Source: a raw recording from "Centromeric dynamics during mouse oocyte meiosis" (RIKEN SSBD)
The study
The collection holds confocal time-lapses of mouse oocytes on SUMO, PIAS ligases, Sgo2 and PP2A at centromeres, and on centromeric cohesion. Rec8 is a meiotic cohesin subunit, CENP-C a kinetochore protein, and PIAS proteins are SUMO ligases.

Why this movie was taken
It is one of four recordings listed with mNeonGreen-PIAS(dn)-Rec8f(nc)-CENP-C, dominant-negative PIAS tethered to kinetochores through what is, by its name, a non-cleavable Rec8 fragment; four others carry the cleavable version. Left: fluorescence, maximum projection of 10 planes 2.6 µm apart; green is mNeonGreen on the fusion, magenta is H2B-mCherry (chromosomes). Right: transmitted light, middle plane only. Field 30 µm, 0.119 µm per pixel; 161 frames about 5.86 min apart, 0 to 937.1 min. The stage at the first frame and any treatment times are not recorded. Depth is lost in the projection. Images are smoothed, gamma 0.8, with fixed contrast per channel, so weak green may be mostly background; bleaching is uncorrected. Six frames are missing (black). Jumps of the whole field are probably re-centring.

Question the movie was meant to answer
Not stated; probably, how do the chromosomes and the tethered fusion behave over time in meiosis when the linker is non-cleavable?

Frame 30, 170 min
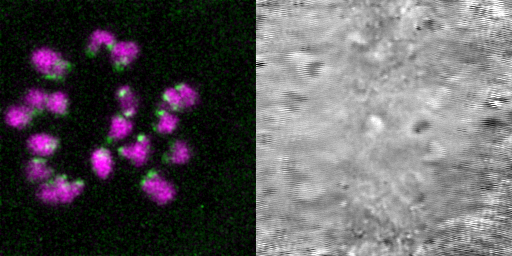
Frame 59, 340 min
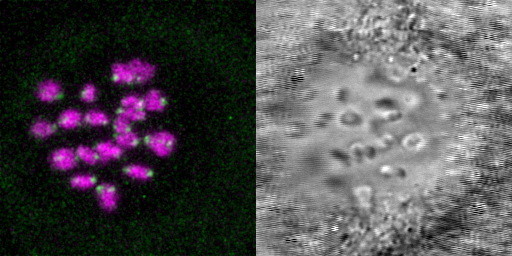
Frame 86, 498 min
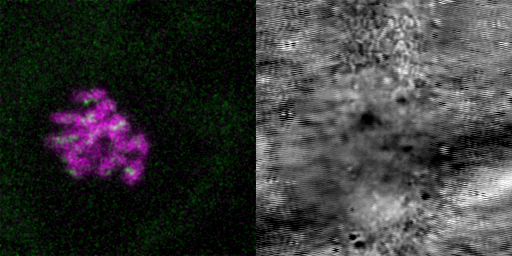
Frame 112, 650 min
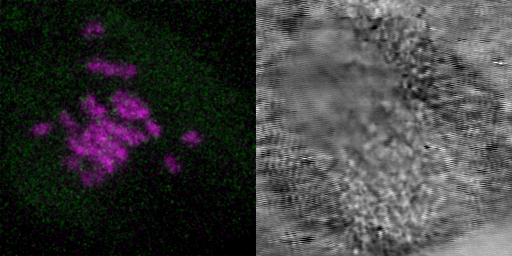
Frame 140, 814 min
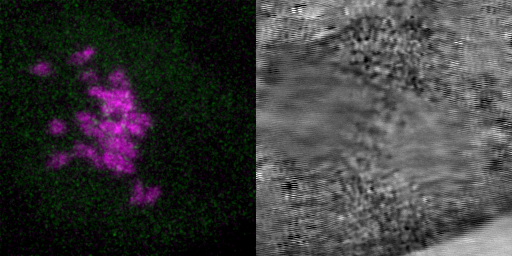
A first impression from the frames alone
Fusion foci survive anaphase I but fade on meiosis II entry. Seen: foci are clear on the compact set at 451-498 min, weaker at 504 min, and close to background by about 545 min, faster than their earlier slow dimming. A non-cleavable linker predicts retention at anaphase I but does not predict loss here, and the cleavable recording fades at the same step. Inference: kinetochore binding through CENP-C or the fusion's stability may change on meiosis II entry. Chromosomes spreading apart in depth could also lower the projected peak signal.

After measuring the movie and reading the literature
Tethered PIAS brightens on chromosomes between meiotic divisions
In four of five usable egg-cell movies (a fifth is cut by the field edge) the green fusion protein brightened over the packed chromosomes between the two divisions and dropped within about half an hour as they reopened, so the reported fading is largely the end of a short brightening, although image projection may add to it.

The tests that would settle this could not be run: integration in the raw stacks, a neutral green control, and CENP-C or PIAS alone under the same tag. What follows is what maximum projections allow.

A dominant-negative PIAS was fused to CENP-C to sit on kinetochores of mouse oocytes. The first reader saw its foci survive anaphase I, then fade on meiosis II entry, and suggested that kinetochore binding changes there.

The fade is in the pixels. Integrated green on the retained set drops from 174k to about 50k between 486 and 522 min, while H2B-mCherry on the same mask hardly changes. The green/red slope is 8 to 16 times steeper than metaphase I dimming in the four well-framed movies.

The first reading missed the rise before it. As chromosomes pack after anaphase I, green/red climbs 1.9 to 2.5 fold, mostly over the chromatin, with kinetochores still brighter within it. Rise and fall are clean in four of six movies: three non-cleavable and one cleavable, 48 to 70 min after anaphase I. A fifth shows the trend at the field edge; the sixth shows no clear rise but loses the retained set.

Lasting kinetochore loss is not established. Against the earlier dimming shared among half the chromosomes, late focal signal is 0.45 here and 0.68 in L33, but 1.01 in L1 and 1.73 in L20. Total green returns near trend here and in L33 and stays above it in L1 and L20.

Projection could have produced part of this, and I cannot exclude most of it. A compact mass looks brighter, and red is under-counted in L20, L33 and L4, which inflates the ratio. Yet green per half-set rises 1.7 to 2.6 fold without red normalisation in the four clean movies, and at matched small areas green is usually higher on opening than on packing. At larger areas this reverses here and in L33, and in L20 the peak coincides with tightest packing.

My reading, at about 0.65, is that binding contributes: the fusion gathers on chromosomes between the divisions and leaves as they reopen. The mechanism is untested. One cleavable movie suggests that the linker is not the cause. The nearest paper I opened cites a PIAS requirement after anaphase I; CENP-C turnover is known to change with cell cycle in chicken cells. The probable source, Ding et al. 2018, may already show PIAS enrichment at telophase I, as I recall but could not check. Only the live time course of this fusion is left as possibly new.

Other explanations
1. Compaction and maximum-projection optics alone (about 0.3). For: green is highest near smallest area; foci crowd; 2.6 µm planes sample foci and chromosomes differently; red under-counted in 3 movies. Against: green per half-set rises even without red normalisation; mostly higher at matched area on opening. Surely contributes some.

2. Net kinetochore loss at meiosis II entry, the first reader's inference (about 0.2). Late focal excess over trend: main 0.45, L33 0.68 for; L1 1.01, L20 1.73 against. Total green over trend at 40-160 min is 1.17, 1.14, 1.74, 2.25 respectively, so it never falls below. The trend is an exponential extrapolated to half the chromosomes, and a poor model where totals stay above it.

3. Bleaching alone (under 0.05). Against: a rise precedes the fall and the slope is 8-16x steeper.

4. Bleed-through, saturation or contrast floor (under 0.05 as cause). Against: early green/red at or below 0 in main, L20 and L33 (L1 uninformative); at most 36 red and 16 green pixels saturate. Late diffuse baseline could be bleed-through or floor-biased.

5. Separase cutting the linker (under 0.05). Against: same change in non-cleavable movies, about an hour after anaphase.

6. PIAS/SUMO recruitment versus changed CENP-C binding: sub-cases of the preferred reading, not separable here.

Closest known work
Nearest paper opened: PMC12436617 (passages). It cites the SUMO pathway and PIAS as required for pericentromeric cohesin maintenance after anaphase I; same cell and stage, but no localisation course of this fusion.

PMC8942963 (passages opened): CENP-C mobile in interphase, immobile in mitosis in chicken cells; differs in species, mitosis, and turnover rather than amount.

PMC8629431 (passages opened): CENP-C-targeted TEV protease in mouse oocytes; no fusion intensity course in the passages returned.

PMC9194678 (passages opened): PML with SUMO around chromosomes during and after resumption; fixed oocytes, no telophase I course in the passages returned.

PMC6679583 (search abstract only): SUMO-dependent dynamics in C. elegans oocyte anaphase.

Ding et al. 2018 (not opened): probable source; from memory, PIAS and SUMO2/3 enriched near centromeres at telophase I.

Left as possibly new: only the live time course of this fusion, namely a mostly chromatin-wide rise and a fall within about 40 min, in non-cleavable movies and one cleavable movie.

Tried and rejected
Peak brightness alone was replaced by whole-set integrals, since crowding inflates peaks. Foci counts were not used: crowding and a noise-dependent threshold make them unreliable. Focal/diffuse splitting is approximate, since light between crowded foci counts as diffuse. Cleavable L55 was rejected because the retained set leaves the field; L4 is kept only as a trend because it is cut by the edge. A consistent late focal drop below the metaphase I trend was tested and failed in 2 of 4 movies. A consistent return of total green to trend also failed: main and L33 return, L20 and L1 stay above. Cleavable L31 and L30 were not opened (limit of 5). No direct precedent or source text was found by search.

